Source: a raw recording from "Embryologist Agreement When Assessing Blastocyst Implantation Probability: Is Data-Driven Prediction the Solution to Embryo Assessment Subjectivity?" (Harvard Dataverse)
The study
Each recording follows one human IVF embryo in a microwell. The deposit's spreadsheets show that embryologists and a model graded the videos for implantation probability. There are no treatment or control groups; this embryo's grade and outcome are not given in the caption.

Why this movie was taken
It is one recording of the collection, not chosen for what it shows, and may be uneventful. One living embryo is filmed in a time-lapse incubator (EmbryoScope-type, inferred). Grey is label-free transmitted light at one focal plane, with no fluorescent marker; the large ring is the well wall. 468 frames, about 15 min apart, run from 1.4 h to 118.1 h on the instrument's clock (zero inferred to be insemination); frame 100 = 26.1 h, 200 = 51.2 h, 300 = 76.2 h, 400 = 101.1 h. Insemination method, culture conditions and pixel size are unknown. Frames were resampled from 659, so an occasional one repeats. Later footage without an embryo was cut; corner labels were blanked. The movie is compressed, shrunk and unregistered; structures outside the focal plane may be unclear. Abrupt whole-field changes in position, focus or brightness are probably from the instrument or dish handling.

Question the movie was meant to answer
How does this embryo's appearance change over the recorded period, and when?

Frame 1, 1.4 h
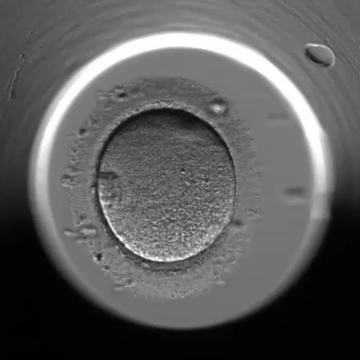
A single human egg, about an hour and a half after insemination, is probably in the earliest steps of activation and remains one undivided cell. Granular ooplasm, rich in mitochondria and maternal RNA and protein, almost fills the zona pellucida, the broad glycoprotein coat around it, leaving only a very narrow perivitelline space. Small bodies on the outer zona are probably leftover corona cells or debris. The egg has been stripped of most of its cumulus, which fits sperm injection but does not prove it. I see no pronuclei and cannot confidently identify a polar body; a small irregularity at one margin of the egg could be a surface feature or something lying over it. Absent pronuclei are expected this early, so the frame cannot show whether fertilization succeeded.

In human eggs generally, sperm-triggered calcium oscillations release meiotic arrest, the second polar body is extruded within a few hours, and two pronuclei form, then break down at about a day. Cleavages then partition the stored cytoplasm without growth, the embryonic genome takes over around the four- to eight-cell stage, and the cells compact and pump fluid to build a blastocyst by about day five. With no treatment involved, the recording tests which of these steps this embryo reaches, and when.

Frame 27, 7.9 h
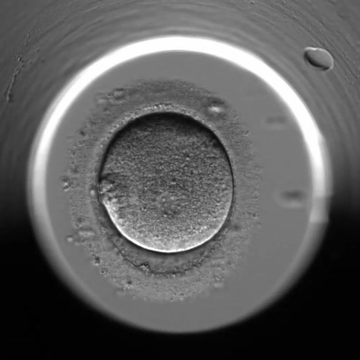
The egg has pulled in and rounded up, a change that fits activation after sperm entry but does not prove it. Its long axis shortens while the zona stays about the same size, so the perivitelline space widens into a clear crescent at one end. Most of this happens by 4.6 h, and it slows afterward. Fluid loss, stronger actomyosin tension in the cortex and cortical granule release could all contribute; none is visible here.

The irregularity noted earlier persists at the same margin, which makes drifting debris unlikely. By 5.6–6.9 h it has a notched edge and a faint curved outline against the zona. This could be a polar body, possibly the second, since human eggs usually extrude it around this time, but I did not see it separate.

By 7.9 h a small cluster of coarser granules lies below the egg's centre. Organelles often gather around forming pronuclei, but with no nuclear outline or nucleoli resolved, fertilization remains unconfirmed.

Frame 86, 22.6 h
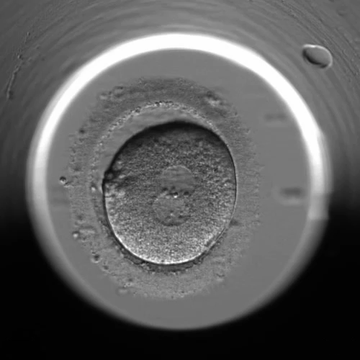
The egg has become a two-pronuclear zygote, strong evidence of normal fertilization. A pronucleus emerges where the coarse granules lay, so those were probably nucleolus precursor bodies rather than gathered organelles. By 9.9 h it is a clear disc with these bodies scattered through it, and it enlarges over the next few hours. A second, overlapping pronucleus is clear by 14.6 h; it may have been hidden earlier.

The pair then turns and moves to the egg's centre, probably drawn along microtubules by dynein. By 20.1 h the nucleolar bodies line up where the pronuclei meet. Other work in human and bovine zygotes shows chromatin clustering with them there, readying both genomes for a shared spindle. DNA replication probably runs alongside, unseen here.

From 17.6 to 20.1 h, granules draw inward and leave a clearer cortex, probably organelles moving toward the pronuclei. By 22.6 h the zygote has shifted, opening space at the opposite end of the zona; contraction or handling could explain this. Both pronuclear envelopes remain intact. The marginal bodies persist, consistent with polar body material.

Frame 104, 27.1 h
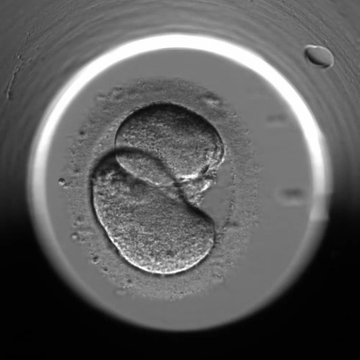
The zygote completes its first mitosis and becomes a two-cell embryo. Both pronuclei, with nucleolar bodies still gathered at their contact, are intact at 23.4 h; by 23.6 h only faint outlines remain, and by 23.9 h these are gone. CDK1–cyclin B activity probably dismantles their envelopes, letting spindle microtubules capture both parental chromosome sets. The ooplasm then looks evenly granular for about 2 h while the cell stays round, the likely period of spindle assembly and chromosome alignment, neither visible here.

Cleavage is much faster: within about 15 minutes, between 25.9 and 26.1 h, probably under an actomyosin ring, the zygote divides into two smooth, overlapping blastomeres, partitioning its stored cytoplasm without obvious growth.

By 27.1 h both cells have changed shape. The larger-looking one is bean-shaped, and irregular, bleb-like material fills the cleft on the side opposite the marginal bodies. Cortical remodelling after cytokinesis with some fragmentation is likely; an early second furrow is possible, but no third cell has separated. Overlap prevents a reliable comparison of volumes.

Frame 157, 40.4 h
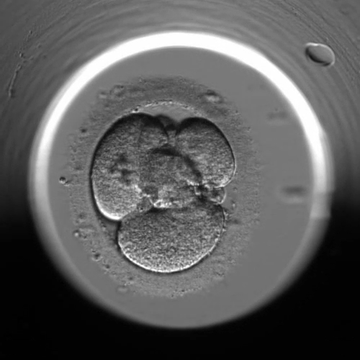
The embryo moves beyond two cells, first gaining a small third body and then completing its second round of cleavage. By 29.4 h the larger blastomere has lost most of its bean shape, so that shape was probably transient cortical remodelling. The other blastomere is more restless: a notch opens across it at 28.1 h and travels along the cell, one lobe shrinking as the other grows, until its outline is nearly smooth again at 29.1 h. From 29.6 h a smaller rounded body sits behind this blastomere and persists. In other human embryos, blastomeres often roll and shed fragments soon after first cleavage (PMC6521525), so this is probably a large anucleate fragment. If nucleated, it arose only 2–3.5 h after first cleavage, too soon for a normal DNA replication cycle; elsewhere such direct cleavage is linked to chromosome missegregation. No nucleus is resolved.

The large blastomere then furrows at 38.9 h and by 39.1 h has split into left and lower cells, about 13 h after first cleavage. Its sister follows between 40.1 and 40.4 h, leaving a right-hand cell and an overlapping central one. Both are usual second cycles, little more than an hour apart. The left cell carries a dark patch resembling its parent's, perhaps inherited organelles. I count four cells plus the small third body. Small fragments persist in the clefts.

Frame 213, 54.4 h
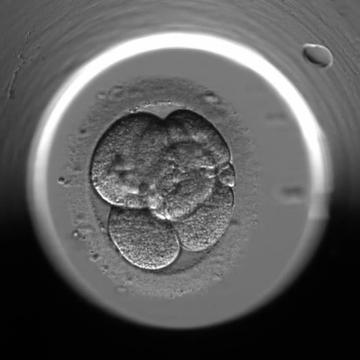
The embryo spends most of this interval between cleavages, then begins its next round when the lower blastomere divides. By 42.6 h the cells have shifted into a tighter, more overlapping arrangement, probably as cortical tension relaxes after cytokinesis and contacts readjust. They then change little for about ten hours, presumably while copying DNA and preparing for mitosis, although no nuclei are resolved.

The lower cell has rounded up by about 52.6 h, as expected before mitosis. It is still single at 53.6 h, is furrowed at 53.9 h, and by 54.1 h is replaced by two smaller, smooth cells separated by a cleft, about 15 h after it arose. Its apparent sister on the left becomes rounder but shows no furrow, so the two are out of step. Mild asynchrony is common in human embryos, and this cell may be approaching division. I now count at least five cell-sized bodies, with more possibly hidden by overlap. Genome activation is expected around this stage but cannot be seen here. The left cell's dark patches and small marginal bodies persist, and distinct cell outlines show that compaction has not begun.

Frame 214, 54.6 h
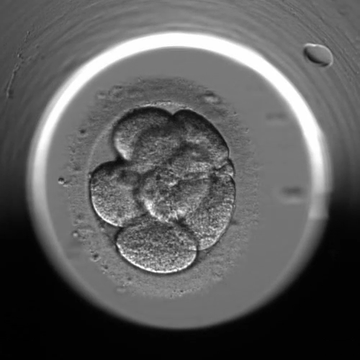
The left blastomere now cleaves, catching up with its presumed sister, so the rounding seen at 54.4 h was probably mitotic. Within about 15 minutes its single convex outline is replaced by two smooth lobes, upper and left, with a deep notch between them opening onto the zona. This speed fits an actomyosin ring closing after chromosome separation, though neither ring nor chromosomes can be resolved, and the overlapped inner side hides whether the daughters have fully separated.

The cell divided roughly 15.5 h after it arose and less than an hour after its sister, so the two were nearly synchronous. The new daughters take up space differently within the zona and probably push on their neighbours: the lower blastomere turns to lie more crosswise and slides over the right-hand one. Some dark material remains at the left daughter's inner edge, perhaps inherited from its parent's patches. I count at least six cell-sized bodies, still distinct and uncompacted.

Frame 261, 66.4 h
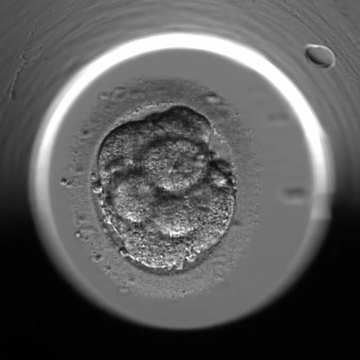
The blastomeres spread onto one another and smooth their shared outline, then round up again. By 56.6 h the deep notch between the new upper and left daughters has closed to a shallow one, as expected once cortical tension relaxes after cytokinesis. Flattening continues more slowly, and by 62.4 h the upper cells form nearly one contour with hard-to-trace boundaries. The lower cells keep a notch between them until about 63.4 h, and it too has smoothed by 64.1 h. This goes beyond the earlier post-division settling and suggests early, incomplete compaction, in which E-cadherin contacts and actomyosin tension at the free surface pull cells together; neither is visible here.

The upper cells loosen while the lower ones are still closing up. A rounded upper-right cell stands out from 63.6 h with its clefts reopened; between 64.6 and 64.9 h it pulls off the zona, and by 65.1 h two overlapping profiles lie in its place. Between 65.9 and 66.1 h at least three rounded bodies abruptly bulge over the centre. Mitotic rounding and new divisions probably loosened these contacts, but I saw no furrow and overlap prevents a count. Small beads accumulate along the margin from about 60 h, probably fragments or membrane blebs.

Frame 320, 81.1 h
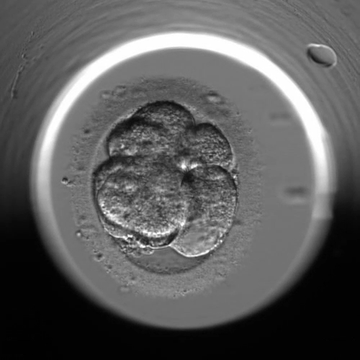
The blastomeres repeat the spread-and-round cycle, and compaction does not hold. By 67.6 h, the cells have drawn away from the lower zona, opening a perivitelline gap. A broad central mass shows only faint internal boundaries, as expected if cells flatten along adhesive contacts. From about 71 h a rounded lobe stands out at the upper left, and between 78.6 and 81.1 h cells round up, reopening deep clefts. Mitotic rounding or weakened adhesion could cause this, and I saw no furrow close. In other human morulae, about 60% loosened and re-compacted, and most of those episodes were not tied to division (PMC9883889).

A thin, clear flap swells from the lower-right surface at about 70 h and is drawn back by about 75 h, so it was probably a large bleb. Separately, a granule-poor band appears inside the right-hand cytoplasm from about 73 h and broadens to the lower-right cell's pole by 76–78 h, where it remains; organelles have probably moved inward there.

At 81.1 h I count at least six bodies, one unusually large. Overlap hides others, but slowed cleavage, failed cytokinesis or cell fusion remain possible. Fragments stay outside the cells, and no cavity has formed.

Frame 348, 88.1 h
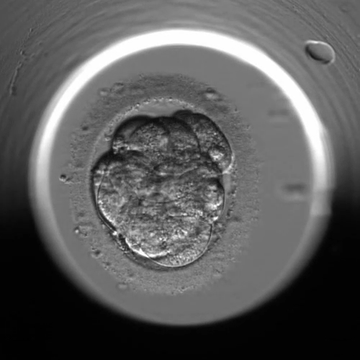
The embryo begins another round of division, then flattens into a partly compacted mass. Between 81.4 and 81.6 h, a notch splits the long lower-right cell into a granular right-hand body and a paler lower one, probably a cleavage that passed the granule-poor pole mainly to the lower daughter. The large central body then spreads over both, most rapidly by 83.4 h.

From 84.6 h change is slower. The central mass widens, and its inner boundaries fade to fine curved lines by 88.1 h, as expected if E-cadherin contacts and cortical tension draw cells together; neither is visible. Upper cells stay outside this smoothing. There, one broad dome at 86.9 h becomes at least two rounded outlines by 88.1 h, suggesting another division or cells sliding into view.

The mass settles into the lower zona, closing the gap there and opening one above. Overlap prevents a count, and I see no blastocyst cavity.

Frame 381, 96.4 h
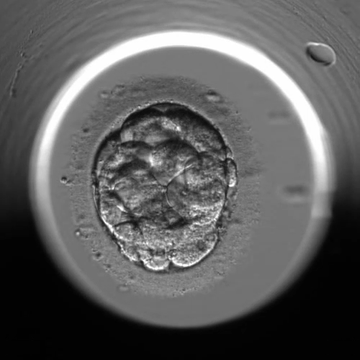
The embryo loosens its partly compacted mass again, then packs smaller-looking cells into a rounder whole that nearly fills the zona. Clefts open abruptly at 89.1 h, partly close by 90.1 h and reopen by 90.6 h; by 92.4 h at least nine cell-sized bodies bulge around a central gap. Rounding for mitosis, perhaps with weakened adhesion, probably caused this. More and smaller profiles follow. One lower cell shows a notch from 94.1 h, is heart-shaped at 94.6–94.9 h and has become two separate profiles by 95.6 h, probably a cleavage seen in progress. This argues against a general arrest of cleavage.

By 96.4 h the central gap has closed into thin, straight boundaries meeting at a three-way junction, as expected when adhesive cells pull together. Upper cells now flatten into a smooth dome against the zona, closing the upper gap. Fluid pumped between cells could help this expansion, but pale patches there show no definite blastocoel, and deep grooves remain below. A small body that emerged at the right flank by 94.1 h is now pressed flat beside the zona, probably a fragment or cell left out of the mass.

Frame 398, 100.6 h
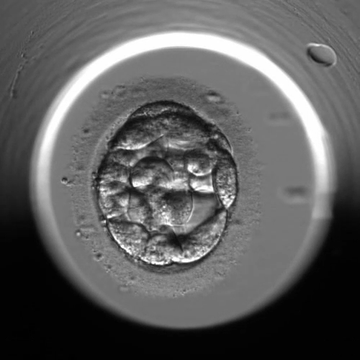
The embryo begins to cavitate, so the pale patches at 96.4 h were probably early fluid pockets. Between 97.1 and 97.9 h, clear spaces open between an outer layer and rounded inner cells. Their angular corners fit fluid collecting between cells better than vacuoles inside them. Outer cells flatten into wedges along the zona, especially below, an early trophectoderm-like form. In mammalian blastocysts, Na⁺/K⁺-ATPase drives ions inward, water follows, and tight junctions hold the fluid; that is likely here but unseen. The spaces widen slowly to 99.4 h.

Within the next 15 minutes, by 99.6 h, the embryo collapses: it pulls back from the upper-left and lower zona, its profile shrinks by about 13%, and most of the spaces close. Leakage through junctions loosened by contraction or mitosis is likely. By 100.6 h, it has regained more than a third of the lost area, with a broad clear space at lower right, so pumping and sealing have probably resumed. Inner cells still cross the cavity, and no distinct inner cell mass is resolved.

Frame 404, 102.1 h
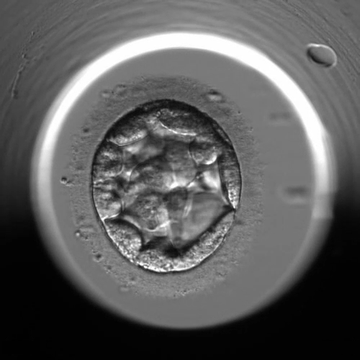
The embryo re-inflates, regaining its former profile about two hours after the collapse at 99.6 h, so its outer layer can hold fluid again. Its surface pushes out against the zona on nearly all sides, most noticeably between 101.1 and 101.4 h, and the upper-left gap closes. A new space opens beneath the upper cells by 101.4 h, while the lower-right space extends under the inner cells. Probably, ion-driven water entry is raising pressure and beginning to join separate pockets into one blastocoel.

The outer cells stretch as they are pushed outward. The right-flank cell thins, and the lower cells smooth into an almost continuous curved layer, more clearly trophectoderm-like. Inner cells lose their rounded outlines and are drawn into angular, strand-like shapes across the cavity, as expected if adhesions still tether them to neighbours.

A left-flank cell rounds up at 101.4 h and is replaced by flatter, smaller profiles by 102.1 h. Mitosis is likely, though I saw no furrow. No distinct inner cell mass is resolved.

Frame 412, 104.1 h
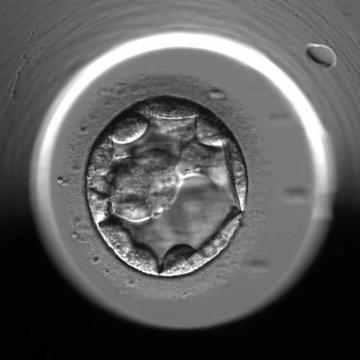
The embryo becomes a blastocyst with one dominant cavity, and its inner cells gather into a candidate inner cell mass. Between 102.4 and 102.9 h, the strands tethering inner cells to the lower wall disappear, letting the spaces below them join. Rising fluid pressure probably broke or peeled these adhesions, though cells retracting out of focus could contribute.

The freed cells then draw up and to the left. Their ragged lower edge smooths by 103.1–103.4 h and forms a rounded, continuous contour by 103.9 h, as expected if cadherin adhesion and cortical tension minimise the surface facing the fluid. A bridge still joins the cluster to the right wall, so the upper spaces may remain partly separate from the large lower-right cavity. Position alone does not establish epiblast or hypoblast fate.

The embryo widens by nearly a tenth and pushes the inner zona outward, so fluid entry still exceeds leakage. Spaces also open beneath the upper wall, where outer cells now stand as separate domes. At 104.1 h a lower-wall cell bulges into the cavity, possibly rounding for mitosis, while the right-flank cell stays thin and stretched.

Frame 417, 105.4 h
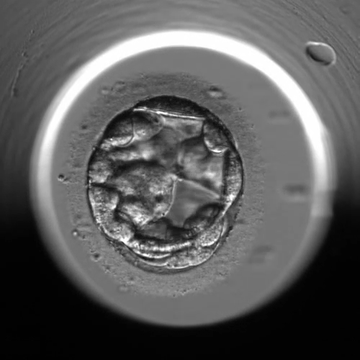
The blastocyst swells for another hour, then partly collapses within about 15 minutes. Until 105.1 h it widens slightly while the inner cells round into a tighter cluster and the cavity enlarges, so fluid entry still exceeds leakage. At the upper left, one domed outer cell gives way to two adjacent rounded profiles by 104.9 h, perhaps a division, though no furrow is resolved. The lower-wall bulge suspected of mitotic rounding persists to 105.1 h without visibly dividing.

By 105.4 h the lower wall has pulled off the zona, thickened and folded inward, and the cavity has shrunk. This speed fits fluid escaping through a breach in the outer layer's seal, perhaps where a junction gave way under tension, helped by actomyosin contraction and elastic recoil; handling or dying cells cannot be excluded. The upper wall holds its place and the inner cluster stays together. Such collapses are common in human blastocysts, and later re-expansion would show that the seal can recover.

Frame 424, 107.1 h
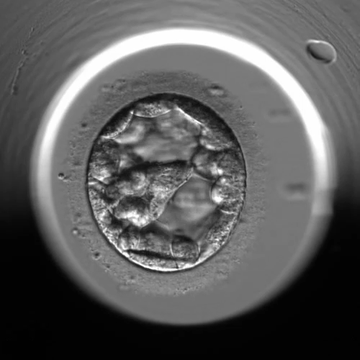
The blastocyst re-inflates, so its outer layer has recovered a working seal. Fluid pumping probably never stopped, and resealed junctions let pressure rebuild. The lower wall returns to the zona first, mostly by 105.6 h, and by 106.4 h the embryo fills a smooth oval. The zona narrows slightly until about then, as an elastic coat would when pressure drops, then widens by about 5% by 107.1 h.

The upper domed cells flatten against the zona between 105.9 and 106.4 h, while granular, thicker profiles replace the thin right-flank cell. Wall recoil, cell sliding or embryo rotation could explain this abrupt change; division is possible, but I saw no furrow.

The inner cluster is drawn into a wedge reaching the right wall, separating upper and lower-right spaces in this plane, though these may connect elsewhere. The bridge to that wall survives the collapse, so adhesion probably holds while rising pressure stretches the cells.

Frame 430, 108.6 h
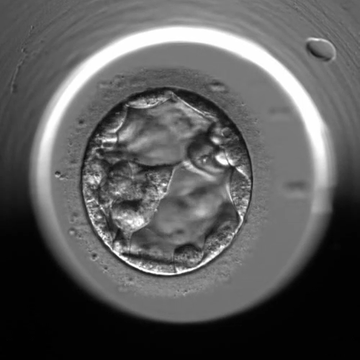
The blastocyst keeps inflating without another collapse, so the seal that recovered after 105.4 h is holding and fluid entry exceeds leakage. The embryo widens by about 8% and lengthens by about 5%, fairly steadily, pushing the inner zona outward.

The growing cavity stretches the outer layer unevenly. The rounded right-flank cell flattens into a thin lens against the zona, mostly from 107.6 h, as expected of trophectoderm under tension. Just above it, a smooth, bulging profile replaces a granular one by 107.6 h and stays rounded; a cell resisting stretch, an early mitosis or a cell moving into focus are all possible.

The inner cluster shortens to the left, and its broad wedge tip narrows by 108.4–108.6 h to a fine bridge to the right wall, probably a remaining adhesion. A thin strand also appears between the cluster and the lower wall. The lower-wall bulge, if the same cell since 104.1 h, has stayed rounded too long for ordinary mitosis, which weakens that earlier suggestion.

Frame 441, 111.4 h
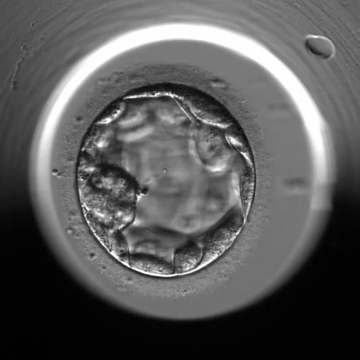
The blastocyst loses its last visible tether across the cavity, and its inner cells round into a compact cluster on the left wall, now a clearer inner cell mass. First the whole embryo shrinks by about 5–7% between 108.6 and 109.1 h, zona included, probably through a small leak or contraction; its wall stays against the zona. Steady re-expansion regains the lost width by about 110.4 h and exceeds it by about 5% at 111.4 h.

The bridge to the right wall becomes a beaded thread by 109.1 h, as stretched membrane tubes often do when surface tension pinches them. Between 110.4 and 110.9 h it apparently lets go on the right, and by 111.4 h its beads have recoiled onto the cluster. One open cavity now fills this plane, so the earlier separation was probably temporary.

Upper-wall cells flatten further, while a rounded, granular cell hangs inward at upper right. The lower-wall bulge persists undivided. Cell fates remain unknown.

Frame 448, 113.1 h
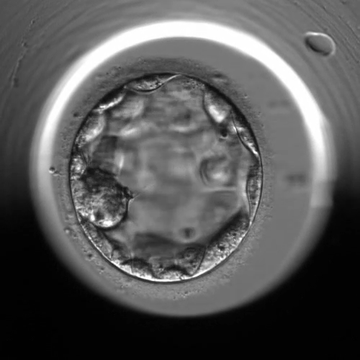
The blastocyst expands by about 8% in both length and width, so its sealed outer layer keeps taking in fluid faster than it leaks. The inner zona is pushed outward with it, and no collapse interrupts the growth.

The inner cell mass becomes smaller in profile and rounder. By 112.4 h its lower edge has come away from the lower wall, leaving a smooth, rounded border, probably as cell–cell adhesion and surface tension win over the remaining wall contacts; some cells may simply have left focus. The recoiled beads shrink to a point bearing a fine thread. This thread reaches into the cavity at 112.1 h with no visible far attachment and then shortens, as expected of a tether remnant drawn back after release.

The upper wall stretches into thin, lens-shaped trophectoderm-like cells. The rounded upper-right cell abruptly becomes a smaller, irregular profile at 111.9 h, then blurs; division, spreading or movement out of focus could explain this. The long-lived lower-wall bulge loses its dome between 112.6 and 113.1 h, probably yielding to wall tension, without visible division.

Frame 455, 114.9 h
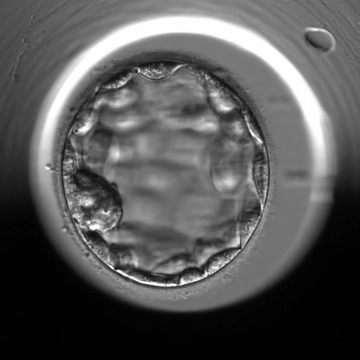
The blastocyst expands by another 7–8% in both length and width without a visible collapse, so its outer layer remains sealed and fluid entry still exceeds leakage. The inner zona is pushed outward throughout.

The outer layer responds unevenly. Between 113.1 and 113.4 h, the broad lower-right slab gives way to two lens-like profiles separated by a notch; cell division is possible, but sliding or a focus change fits equally well, since no furrow is seen. By 114.4 h the upper profile's inner border has been drawn into a taut line, and a stretch of the lower wall has flattened from several domes into a thin sheet, as expected of trophectoderm under tension. The top cell instead bulges farther inward, perhaps resisting stretch or gathering cytoplasm around its nucleus.

The inner cell mass stays attached to the left wall. Its last pointed thread shrinks away by about 113.9 h, so the tether has probably now retracted or broken, and the surface rounds off. The mass then lengthens slightly along the wall, with a rounded, cell-like profile at its upper end; spreading or rearrangement is likelier than measurable growth.

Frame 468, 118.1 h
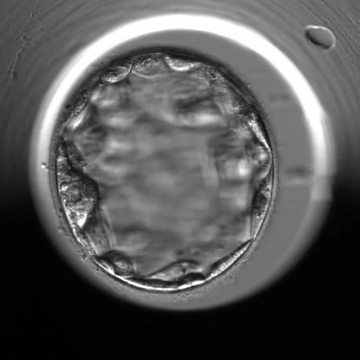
The blastocyst keeps expanding, about 6–7% in both length and width without a visible collapse, so its seal holds to the end of the recording. The zona is stretched much thinner than at the start but shows no breach, so hatching has not begun.

The inner cell mass changes most. It stays rounded to 115.9 h, then a small round body bulges into the cavity at 116.4 h, looks detached beside the mass at 116.6 h and is gone from view by 117.1 h; a shed bleb or an expelled cell is possible. From 116.4 h a pale, streaked sheet also spans the space between the mass and a lower-wall cell. By 117.1 h the mass itself has flattened against the left wall and tapers toward this sheet. Wall tension may be drawing adherent cells out, but rotation or cells leaving focus could also shrink its profile, so cell loss is not established.

Lower-right trophectoderm-like cells thin further. Upper cells instead become several rounded profiles by 117.1 h; division or sliding could explain this, as I saw no furrow. Implantation potential remains unknown.

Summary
The embryo partitions stored egg cytoplasm by cleavage, then uses adhesion, cortical tension and probably ion-driven fluid transport to build a hollow blastocyst. Two pronuclei were clear by 14.6 h and gone by 23.9 h, and first cleavage followed at 25.9–26.1 h. A notch crossed one blastomere at 28.1 h, and a small third body, probably a fragment, persisted from 29.6 h. The two blastomeres divided at 38.9–39.1 and 40.1–40.4 h, giving four cells, and the embryo had at least six cell-sized bodies by 54.6 h. Blastomeres then flattened together and loosened repeatedly from 62 to 92 h, before packing into a rounder mass by 96.4 h. Cavities opened at 97.1–97.9 h, and spaces below the inner cells joined around 102.9 h. The embryo collapsed within about 15 minutes at 99.6 h and again at 105.4 h but refilled each time, so its seal could recover. Tethered inner cells gathered into a candidate inner cell mass, clearest around 111–114 h. By 118.1 h the blastocyst was about 1.5 times the egg's diameter and had thinned its zona greatly without hatching. Ion pumps, junctions, spindles and cell fates were never visible.

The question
The movie answers the question clearly for the main stages and partly for individual cell events. The selected frames show one undivided egg at 1.4 h, separate blastomeres at 54.4 h, a packed mass at 96.4 h, a cavitated blastocyst with inner cells spanning it at 107.1 h, and an expanded blastocyst at 118.1 h. Other frames time pronuclear loss (23.4–23.9 h), first cleavage (25.9–26.1 h), the second-cycle divisions and cavitation (97.1–97.9 h) to within an hour. Overlap in one focal plane leaves cell counts after the four-cell stage, most divisions after 55 h and the exact onset of compaction uncertain. Appearance alone cannot establish chromosome content, lineage or implantation potential.

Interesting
1. A small third body separated only 2–3.5 h after first cleavage, from a blastomere that notched and rolled as it did so, yet the embryo reached blastocyst. Rolling with fragment release is common after first cleavage (PMC6521525), and the parent cell still divided on time, so a fragment is likelier than a direct, chromosomally abnormal cleavage. I am only moderately confident. Multi-plane imaging with a live chromatin marker, then single-cell sequencing, would distinguish these.

2. The blastomeres repeatedly spread together, then rounded up before stable packing. Mitosis may temporarily override weak adhesion, but in a series of 281 human morulae about 60% loosened and re-compacted, and division accompanied only 28.5% of those (PMC9883889). The shape cycles are clear, but their cause is only plausible. Imaging E-cadherin, myosin and chromatin together would show whether loosening follows mitotic entry.

3. Inner cells stayed tethered across the cavity until about 110.5 h, and by 118.1 h the mass was small in profile and flattened against the wall. Cytoplasmic strings are seen in most human blastocysts (81% in PMC10366360), though whether this tether is one is unknown. Expansion may stretch adherent cells and shape the inner cell mass, or rotation may hide it. I am moderately confident about tethering, but not about cell loss. Three-dimensional nuclear tracking, controlled cavity deflation and NANOG, GATA6 and GATA3 staining would test this.

